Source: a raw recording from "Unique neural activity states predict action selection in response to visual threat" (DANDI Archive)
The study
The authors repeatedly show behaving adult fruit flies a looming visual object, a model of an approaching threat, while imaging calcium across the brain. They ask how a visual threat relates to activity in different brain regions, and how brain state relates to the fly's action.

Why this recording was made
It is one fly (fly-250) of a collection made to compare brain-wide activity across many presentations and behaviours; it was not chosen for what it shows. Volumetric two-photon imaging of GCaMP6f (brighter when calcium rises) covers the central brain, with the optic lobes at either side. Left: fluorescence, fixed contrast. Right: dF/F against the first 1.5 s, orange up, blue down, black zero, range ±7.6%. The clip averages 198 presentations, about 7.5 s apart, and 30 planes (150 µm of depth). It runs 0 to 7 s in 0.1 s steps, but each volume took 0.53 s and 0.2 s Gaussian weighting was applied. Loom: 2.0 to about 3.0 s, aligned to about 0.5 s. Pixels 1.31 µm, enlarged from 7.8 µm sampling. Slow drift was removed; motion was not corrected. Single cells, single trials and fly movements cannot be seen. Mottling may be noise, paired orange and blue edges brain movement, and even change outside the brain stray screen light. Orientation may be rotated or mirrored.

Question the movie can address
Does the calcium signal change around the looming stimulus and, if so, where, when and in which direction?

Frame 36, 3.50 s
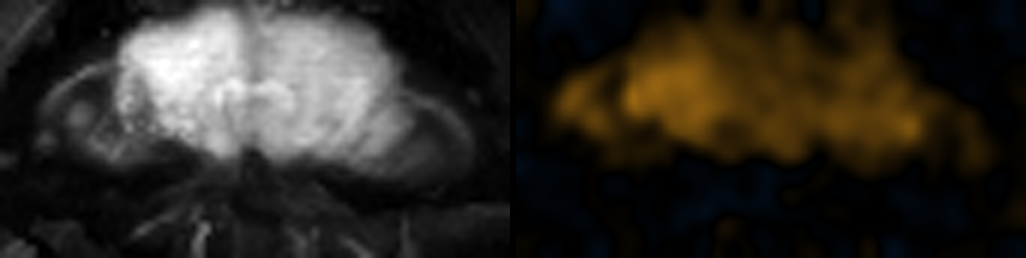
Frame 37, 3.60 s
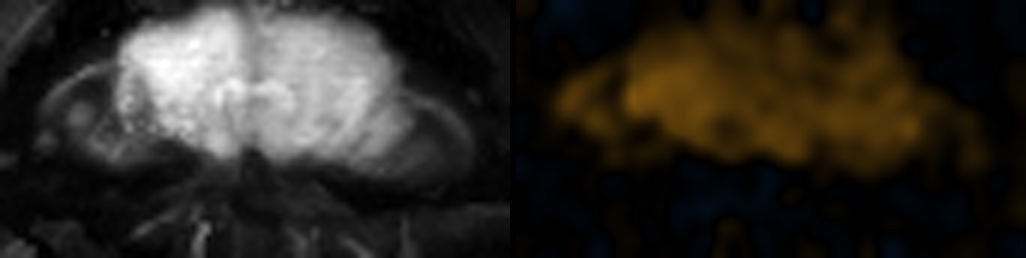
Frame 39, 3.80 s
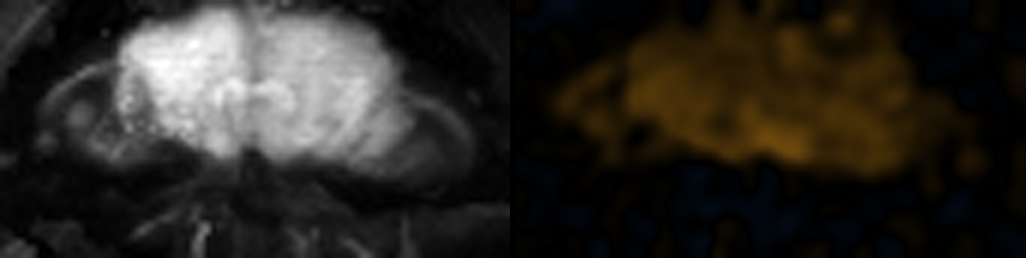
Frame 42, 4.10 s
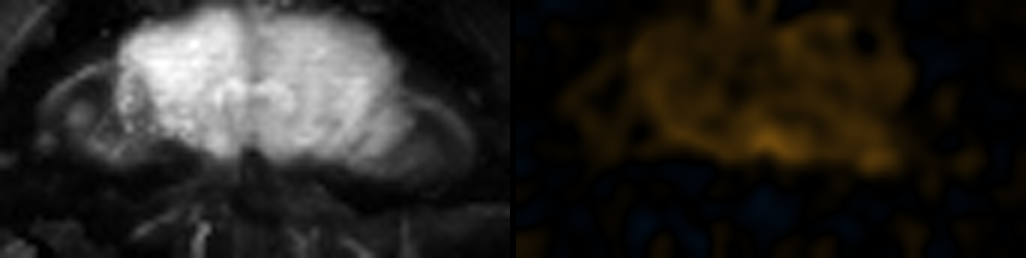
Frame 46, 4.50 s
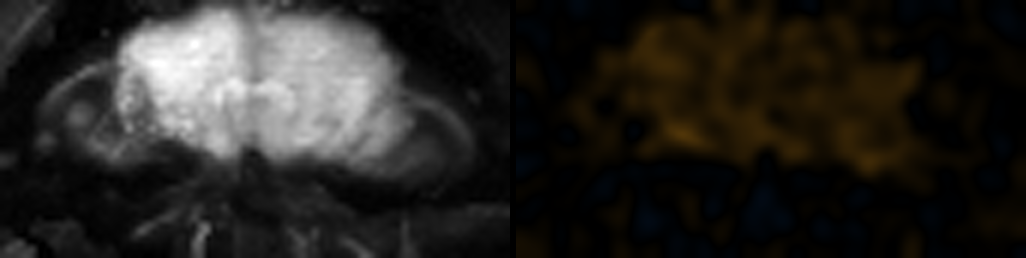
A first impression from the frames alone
A second calcium rise about a second after the lateral peak. Seen: while the lateral populations clear, the margin beside the midline turns upward from about 3.4 s, peaks near 3.3% at about 4.0 s and fades by 4.5 to 5.0 s. Established: indicator clearance alone can only make a signal fall. Inference: this is fresh input, perhaps walking, struggle or arousal triggered by the loom, or brain movement in depth at an edge. A mean over 198 presentations could also come from a few trials with large late responses.

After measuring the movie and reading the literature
Brain edge stays bright late; no second rise
In one of five flies, a strip of the brain's lower edge beside the midline stayed brighter than the rest of the brain about a second after a looming threat ended, but its apparent second rise mostly disappears when a tiny shift of the picture is allowed for.

What speaks against the finding comes first. The reader's second calcium rise needs three tests: that the rise exceeds noise, that it survives movement correction, and that it follows single trials or behaviour. It did not pass the first, lost most of its size in the second, and the third cannot be run on an average.

The margin beside the midline does look as described. It goes from 1.9% at 3.4-3.5 s to 2.8% at 3.9 s, with 3.3% at its best pixel, and has faded by 4.5-4.8 s. But the screen darkens during the loom; adding the lost stray light back makes the first peak (3.3%) about equal to the second (3.5%). The remaining rise, 1.06 points, lies within the same block's quiet-window fluctuation of up to 1.27. When brightness and a small in-plane shift are fitted together, the rise falls to 0.25-0.34, even when the shift is estimated only from neighbouring tissue. The shift is under 0.1 pixel, but the edge is steep. I had dismissed such shifts at first and withdraw that.

What remains is a level. At 3.8-4.2 s this block is 1.53-1.71 points above the brain mean after the shift fit, against a null maximum of 0.50-0.57. The excess appears in 1 of 5 looming averages, at 6 of 38 overlapping rim blocks, strongest beside the midline. None of the other four flies has it at the medial lower margin. Fly-240 has a bigger upturn there, 2.11, but from below baseline, and this fly's top rim rises by 1.15 at the same time. Rim upturns are therefore not specific to the reader's site.

The data were averaged over 198 presentations and 30 planes with no motion correction, sampled every 0.53 s. That processing could have produced the apparent rise through stimulus-locked movement, and movement in depth could still contribute to the level. A few strong trials could also carry the mean.

The cause of the prolonged level is untested. This fly's whole brain is still 1.32% up at that time while the other four are at or below zero, so a behavioural or arousal effect is a reasonable inference; walking is known to raise activity widely (PMC10168698; PMC6395010). The dataset's abstract already reports regional differences in timing, and the full paper was not available. I score the finding low: a late-lasting edge signal in one fly, and a second peak that is mostly artefact.

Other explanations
1. True second input at the margin (about 10%). For: valley and rise survive stray-light correction; a small rise of 0.25-0.34 remains. Against: quiet windows give 1.27; the shift fit removes most of it; 0 of 4 flies repeat it.
2. Movement in depth or deformation also makes the late excess (about 20%). For: the upturn is in the outer two pixels or so of the lower rim (+0.62) while tissue 2.5-5 pixels in falls (-0.65); a larger rise relative to noise occurs at this fly's own top rim (+1.15, null SD 0.33). Against: left and right rims fall (-1.30, -1.06); the excess survives the in-plane fit. Depth is untestable in a 30-plane mean.
3. Slow noise alone for the upturn (about 10%). Against: it does not explain the excess level.
4. Stray light: changes the first-peak height only.
5. A few trials with large late responses: untestable in an average; compatible with the best explanation.
Slow indicator decay or prolonged activity would suffice for a plateau.

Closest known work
Nearest opened paper: PMC10168698 (passages). Same: brain-wide activity tied to walking, with region-dependent timing, mostly after walk onset. Differs: spontaneous or forced walking, no loom in the passages read. PMC6395010 (passages): global GCaMP6 rise with walking, small local change with grooming; no late margin signal in the passages read. Dandiset 001869 abstract: same data, regional temporal patterns by behaviour; full paper unread. PMC7744102 and PMC5293491: search abstracts only, not opened; loom-responsive visual projection neurons and their targets, relevant to the early lateral peak. Left as new: only a late margin excess in one fly, of unknown cause.

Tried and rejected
My first draft said fitted shifts were too small (at most 0.04 pixel) to matter. That was wrong: the shift along y swings from +0.042 to -0.039 pixel, beyond the quiet maximum of 0.031, across a steep edge, and accounts for most of the rise. The R2 gain from adding shift (0.68 to 0.70) did not test this. The whole-patch brightness fit had already shown a plateau (2.3-2.6%).
Checkerboard halves agree, but shared movement would agree too. Prominence scan: late maximum 1.33 against 1.29 before the stimulus. Four sub-blocks rise 0.71-1.97, each under 2 null SDs. Edge bands rise 0.28 and 0.73 (null SD 0.56, 0.46). Regression on lateral and core traces leaves about 2.3 at 4.0 s, outside-window SD 0.44: level, not rise. Neuropil not assigned: orientation unknown.
Not run because the data are absent: single-trial split, behaviour split, depth registration, calcium-insensitive channel.

